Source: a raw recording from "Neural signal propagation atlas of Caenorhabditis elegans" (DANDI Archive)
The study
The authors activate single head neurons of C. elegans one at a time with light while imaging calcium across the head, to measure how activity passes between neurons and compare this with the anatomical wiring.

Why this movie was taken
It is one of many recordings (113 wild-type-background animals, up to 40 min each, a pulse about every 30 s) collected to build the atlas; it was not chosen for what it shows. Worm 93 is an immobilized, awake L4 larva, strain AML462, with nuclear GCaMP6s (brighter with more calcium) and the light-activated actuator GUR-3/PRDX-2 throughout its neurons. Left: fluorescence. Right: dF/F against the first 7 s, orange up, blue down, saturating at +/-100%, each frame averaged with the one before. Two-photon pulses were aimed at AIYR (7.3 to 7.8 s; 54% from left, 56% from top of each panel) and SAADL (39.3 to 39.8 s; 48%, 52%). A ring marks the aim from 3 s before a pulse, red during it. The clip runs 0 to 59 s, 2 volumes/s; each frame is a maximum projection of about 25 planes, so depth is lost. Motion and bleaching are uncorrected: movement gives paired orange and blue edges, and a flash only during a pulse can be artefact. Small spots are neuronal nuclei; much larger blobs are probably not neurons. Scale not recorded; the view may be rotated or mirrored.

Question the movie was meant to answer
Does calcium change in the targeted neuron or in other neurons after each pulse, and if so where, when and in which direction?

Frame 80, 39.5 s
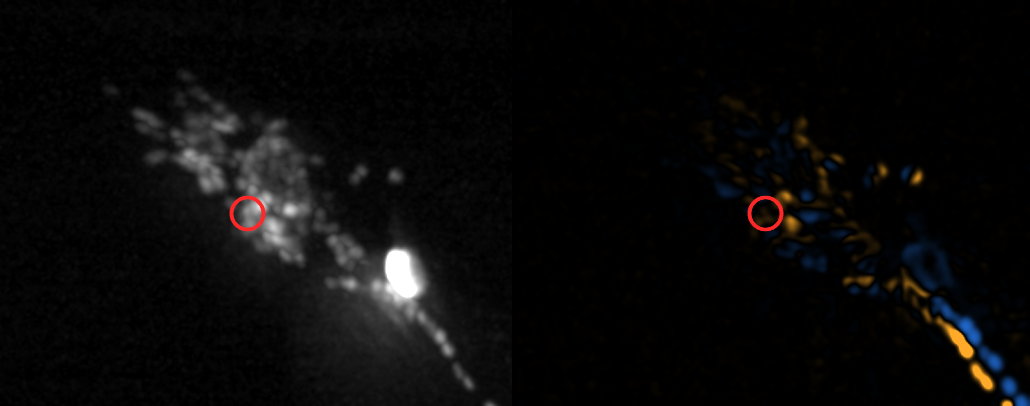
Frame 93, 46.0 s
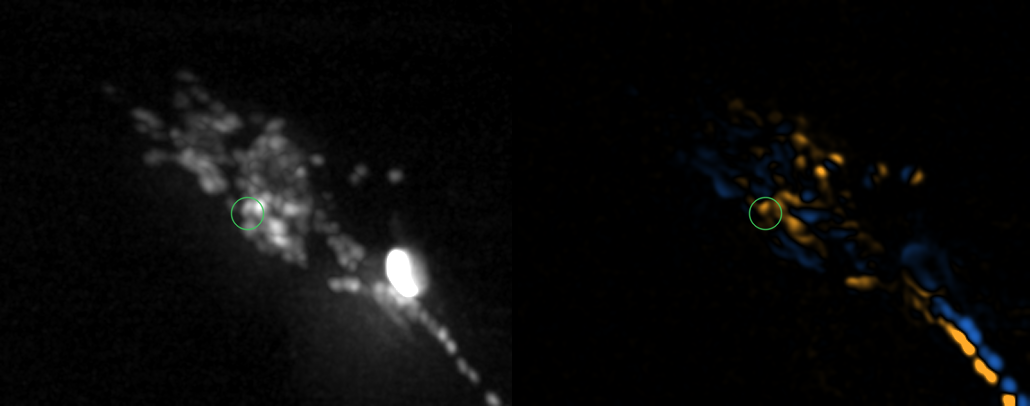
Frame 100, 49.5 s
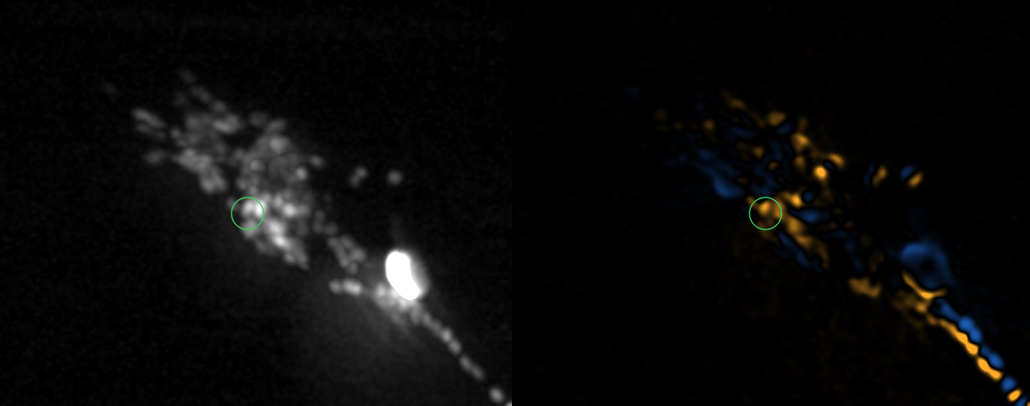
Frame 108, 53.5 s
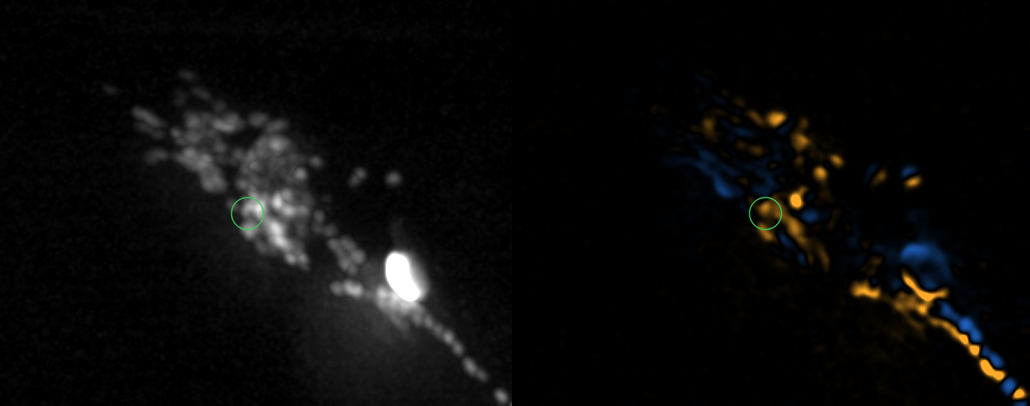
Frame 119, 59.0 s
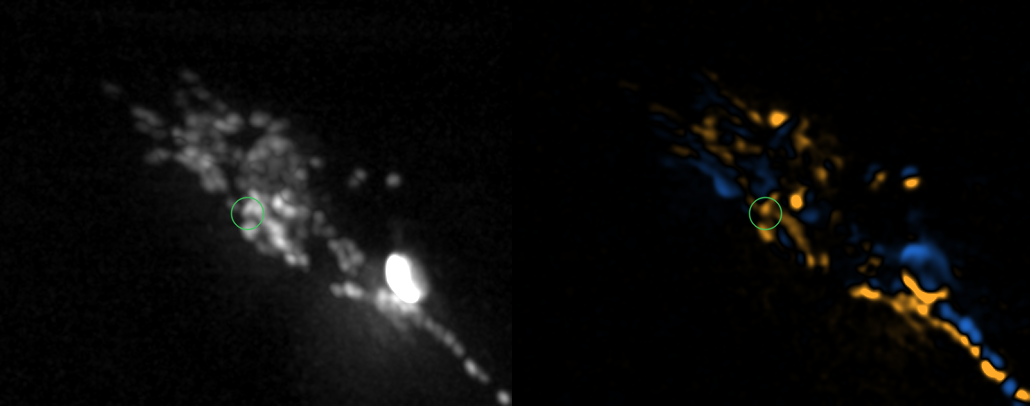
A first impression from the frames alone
A group of head neurons switches to sustained high calcium in a staggered order after the SAADL pulse. Frames: from about 43 s, roughly 4 s after the pulse, several compact spots brighten one after another. The SAADL site and one nucleus across the cluster come first, then a second one there sharply at 45-46 s, then the nucleus between the targets and the one at the front (both strong from about 50 s). Most stay raised to 59 s. Nothing like this followed the AIYR pulse, when one site rose. Inference: a network state was recruited, with SAADL as trigger, as a member, or as a coincidence. The onset order over about 7 s is too slow for simple fast synaptic relay, so peptide signalling, recurrent recruitment or a motor-state switch are worth considering. The head also begins to relax around 43 s, which weakens any claim of causation.

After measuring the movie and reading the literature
Many worm head neurons brighten one after another
In one held worm, 18 of 57 followed bright spots in the head brightened one after another over about 13 seconds, starting about 3.5 seconds after a light pulse at one neuron, but the neck had begun moving before the pulse, so the cause is unknown.

What cannot be tested comes first. This is one pulse in one worm, with no sham, no second SAADL pulse in any offered movie, no neuron names and no depth. Whether the pulse caused the event is therefore open.

What is seen is a real change in the head. Of 57 compact spots, 18 met a fixed criterion for a rise after the pulse. Their half-rise times extend from 42.8 to 55.7 s, with 7 in the first two seconds and 6 at 50-52 s. The first reader's five named sites brighten in the order given. My earlier description as two clean waves does not survive counting every qualifying spot. Slow ramps also make the stagger look greater: the spot between the targets was already above noise at 43.5 s.

The display, with its frame averaging, did not create this, because the left panel was measured. The projection might contribute. Depth shifts cannot be excluded, and neighbours overlap. Eight of 18 spots could be compared at their own pre-pulse position late in the clip, and all eight remained brighter; for the other ten, including the front spot and the one between the targets, that test is silent. Larger discs under a stiff motion field still rise, 1.78-fold between the targets and 3.36-fold at the front, against a registered gain of nearly threefold between the targets that is probably inflated. The excerpt gives only 39 s before the pulse, so recurrence is unknown.

Several results cut against the pulse as cause. The neck began shifting at 36-37 s, before the pulse, and turned back as the first spots rose. SAADL did not lead an unstimulated spot at half-rise. Others cut against a spontaneous switch: no large calcium rise preceded the pulse, the one pre-pulse riser gained only 11%, and similar small changes occur in earlier windows. AIYR took about 8 s to peak, so a slow SAADL response fits too. I lean towards a motor-command-like state change with SAADL as a member, about 55%, against about 30% for a pulse trigger. Peptide signalling is untested; delay does not distinguish it.

In other movies, one of five shows a clear comparable rise, in worm 83 around an SMDDL pulse, with one spot rising early; one is unreliable and three show little.

Coordinated sustained command states in immobilized worms are already described, and early SAA activity within a turning sequence is reported in moving worms. The source paper's caption reports SAADL inhibiting OLLR. What remains new is one unexplained example after one SAADL pulse.

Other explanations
1. Pulse-evoked recruitment through SAADL (about 30%). For: large rises only after the pulse; SAADL about doubles; small SAADL rise at 40-42 s and hinge onset 40.75 s [39.5-41.5]; slow autoresponse fits, since AIYR took about 8 s to peak. Against: pre-pulse movement, no lead at half-rise; n=1. The hinge method put AIYR's onset at 6.25 s, before its own pulse, so it is not precise enough to decide.
2. Peptide signalling in particular (under 5%, inside 1). Untested; the delay does not discriminate.
3. Motion, depth or projection overlap (about 10% for the whole event). For: in the local matched-position test, 10 of 18 spots, including (206,280), (196,289), front and (121,193), had no late frame at their pre-pulse position, so the test is silent for them; the earlier matched-frame test also ended before their main rise. Depth shift is untestable. Against: 8 of 18 could be tested and all 8 stayed raised at matched position (1.22-1.85), two of them with 15 late frames each at 1.52 and 1.56; stiff-field discs still rise.
4. Laser flash or off-target light (about 3%): flash confined to the pulse frame at SAADL.

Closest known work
Nearest: PMC7014571 (Kaplan et al. 2020; passages opened), sustained coordinated brain-wide motor-command states in immobilized worms. Same: several neurons changing together for many seconds in an immobilized worm. Differs: spontaneous, named neurons, no single-neuron pulse.
PMC11326294 (preprint; passages opened): ordered neural sequence in turning, SAA rising as reversals begin, RMD, RIV, SMD and SMB following. Differs: moving worms, named cells; no reversal seen here.
PMC6624016 (passages opened): model of command loops in immobilized recordings; no pulses.
PMC11228852 (TWISP; passages opened): the actuator and strain; no SAADL network event in passages read.
PMC13661047 (opened, no search match; only abstract read): command-neuron clusters.
PMC10632145 (source, passages opened).
Left as new: only that one such event follows one SAADL pulse. No mechanism or causal rule is new.

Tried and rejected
Two discrete waves: withdrawn when all 18 qualifying spots were fitted. Matched neck-position test: insufficient for late spots, replaced by local matching (silent for 10 of 18) and stiff-field discs. The registration shifted (206,280) by about 5 px late, so its +197% may be inflated; stiff disc gives +78%. Flow-free peak for (163,282) was only +35%. Threshold onsets depend on noise. Hinge onsets fail by about a second on AIYR. First batch script for other movies gave no output, rerun. Literature was searched before measurements were done; no measurement was chosen from it.

